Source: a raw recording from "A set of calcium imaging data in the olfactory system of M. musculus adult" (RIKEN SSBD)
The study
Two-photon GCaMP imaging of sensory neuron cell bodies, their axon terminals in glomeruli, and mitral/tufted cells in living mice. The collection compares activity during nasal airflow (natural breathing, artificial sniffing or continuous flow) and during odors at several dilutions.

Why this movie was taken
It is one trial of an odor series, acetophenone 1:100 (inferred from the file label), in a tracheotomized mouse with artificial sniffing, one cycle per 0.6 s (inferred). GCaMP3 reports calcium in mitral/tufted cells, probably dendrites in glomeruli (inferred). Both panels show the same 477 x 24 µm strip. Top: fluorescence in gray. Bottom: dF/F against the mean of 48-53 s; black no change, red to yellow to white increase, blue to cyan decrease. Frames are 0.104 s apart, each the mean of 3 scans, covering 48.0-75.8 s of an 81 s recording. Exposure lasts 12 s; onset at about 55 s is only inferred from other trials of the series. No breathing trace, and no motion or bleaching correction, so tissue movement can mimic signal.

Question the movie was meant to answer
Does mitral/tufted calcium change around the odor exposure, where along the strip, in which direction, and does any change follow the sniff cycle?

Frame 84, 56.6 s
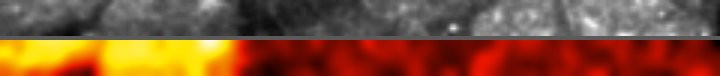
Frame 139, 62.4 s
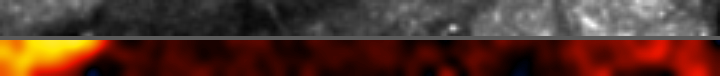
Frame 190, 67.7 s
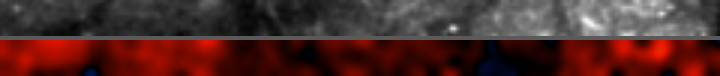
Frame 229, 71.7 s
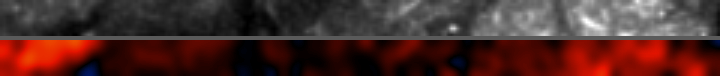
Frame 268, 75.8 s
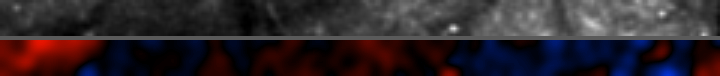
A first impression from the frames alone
A long after-response builds up over several sniffs and regains nearly its end-of-odor size, in one odor-responsive glomerulus. Seen: after the pause, peaks grow from about 47% to about 65% by 69.5-70.2 s, close to the 68% held during odor, then shrink to about 33% with the tissue still raised at 75.8 s. The late glomerulus, strongly driven at onset, does not join in. Inference: if this glomerulus is the most sensitive to acetophenone, a small residue could drive it alone near saturation. The growth over the first sniffs is not what simple washout predicts. It suggests recovery from adaptation or inhibition, or a slow second wave of odor from mucus or tubing.

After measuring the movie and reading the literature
Odor response returns after one silent sniff
In four of four repeats with one odor, one spot in a mouse's smell center gave no calcium rise on a single sniff about when the odor should end, then responded again to every sniff for at least seven seconds; at least part of its apparent build-up can be signals adding up, and the cause of the gap is untested.

Several tests that the interpretation needs could not be run: odor at the nose was not measured, every available movie uses the same odor, dilution and strip, and sensory axons were not imaged. What follows is one glomerulus in four trials; all causes are inferred.

Each glomerulus pools one receptor type, so its sniff-by-sniff calcium reports how strongly that receptor's channel is driven. The numbers in the finding hold. In the main movie peaks stand near 0.69 dF/F at odor end, the signal falls to 0.06, and peaks return as 0.47, 0.60 and 0.66 before declining to 0.33 at 75.5 s. The same sequence occurs in 4 of 4 trials, with the return reaching 82-97% of the last odor peak.

The most robust feature is the gap. In 4 of 4 trials the glomerulus shows no rise at all on exactly one sniff, against at least 0.16 on every other sniff tested, in both display panels. A bright airflow-following region still rises on that sniff, though slightly less than usual in two trials, and keeps its rhythm. The gap comes 12.14-12.19 s after onset. On the same sniff the middle region rises above its prior range in 4 of 4 trials and the late glomerulus in 3 of 4. Movement of at most 0.15 pixel, and averaging of three scans, cannot delete a six-frame event in one region.

The build-up is less certain. Calcium decays slowly enough for sniffs to add up, and constant drive restarted from an emptied baseline predicts the main movie well: 0.43, 0.63, 0.67. But it overpredicts the first peaks in the other three trials. At a 0.4 s decay, drive still climbs in 3 of 4 trials, and on average from 0.74 to 0.88 of odor level. Summation therefore explains roughly half or more of the raw growth, depending on a decay time that is unknown here; recovery or a second odor wave stays possible.

The plainest account of the whole sequence is delivery: one clean breath at switch-off, then odor lingering in tubing or mucus and driving a sensitive glomerulus for seven seconds or more. It responds first at onset in 4 of 4 trials, but only by one frame. Against it, neighbors change the opposite way on the silent sniff, which offset inhibition or a brief surge would explain.

Prolonged returns after odor offset are known (PMC8059884), as are OFF and inhibited glomeruli. What remains new to my reading is the one-sniff silence before return. The source paper could not be read and may plot it. I rate it a reproducible new case of a known kind, quite possibly made by the odor delivery.

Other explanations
A. Offset inhibition silences the glomerulus for one sniff, about 25%. For: no rise (4 of 4) while the middle region (4 of 4) and late glomerulus (3 of 4 beyond prior range) go up; OFF and inhibited glomeruli are reported. Against: no undershoot below baseline (minimum 0.04-0.07 in trials 11-13); no causal test. 
B. Brief concentration surge at valve switching, blocking sensitive neurons and exciting a less sensitive glomerulus, about 15%. Same evidence; no odor record. 
C. Recovery from adaptation or a slow second odor wave as the main cause of the growth, about 30%. For: residual climb in 3 of 4 trials at tau 0.4 s and in 4 of 4 at 0.25 s. Against: trial 15 flat at 0.4 s; main movie fits constant drive. 
D. Airflow stopped for one cycle, about 5%. Against: R2 still rises 0.25-0.31 with steady phase. For: that rise is slightly low in 2 of 4. 
E. Motion, focus or display artefact, below 3%: shift at most 0.15 px, two panels agree, neighbors move oppositely. 
F. Odor-free persistent bulb activity for the tail, about 15%: tail is locked to each sniff and follows a silence.

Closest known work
Nearest opened: PMC8059884. Glutamate signals onto mitral/tufted dendrites include prolonged increases that return slowly to baseline after odor offset, varying by glomerulus. Same: glomerulus-specific, slow post-offset decay. Left as new: a single silent sniff before the return, with neighbors rising; not found in the passages read. 
PMC3578271 (opened): OFF responses in 2-3%, inhibited in 11-12%; no one-sniff gap in passages read. 
PMC3610170 (opened): apparent offset responses can come from sniff bursts; here the sniff clock is steady. 
PMC6597857 (opened): artificial inhalation; some mitral responses outlast sensory input. 
PMC4585128 (opened): adaptation to 30 s odor recovers over minutes, slower than here. 
PMC6397952 (opened): some mitral/tufted cells signal sniff-to-sniff concentration change. 
Not opened: Patterson et al. 2013 (PMC3761593, not open), 'persist as an odor afterimage', and Matsumoto et al. 2009, persistent mitral discharge; titles only, from a check.

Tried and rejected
My first measure of the gap (drive 0.04 at tau 0.4 s) was circular, since tau came from the gap's own decay; with tau 0.25-0.3 s a gap drive of 0.16-0.32 remains. It is replaced by the decay-free rise (0.00 in 4 of 4), so weak residual drive in the gap is not excluded. My claim that residual growth is at most 20% was too strong for single trials and is withdrawn. 'First rise is the largest' holds for trials 12, 13 and 15 and ties in trial 11, but such a rise starts from a low baseline and so does not prove constant drive. Rejected: movement, repeated frames, stopped airflow, sniff bursts. 
Processing: each frame averages 3 scans and the color panel has a 4 um blur and is decoded from compressed colors. These could smear or damp peaks but not delete one 0.6 s sniff (about 6 frames) in one region only, and gray shows it too. Baseline offset not subtracted changes the percent scale, not the sequence. Not testable here: other odors, dilutions, sensory axons.

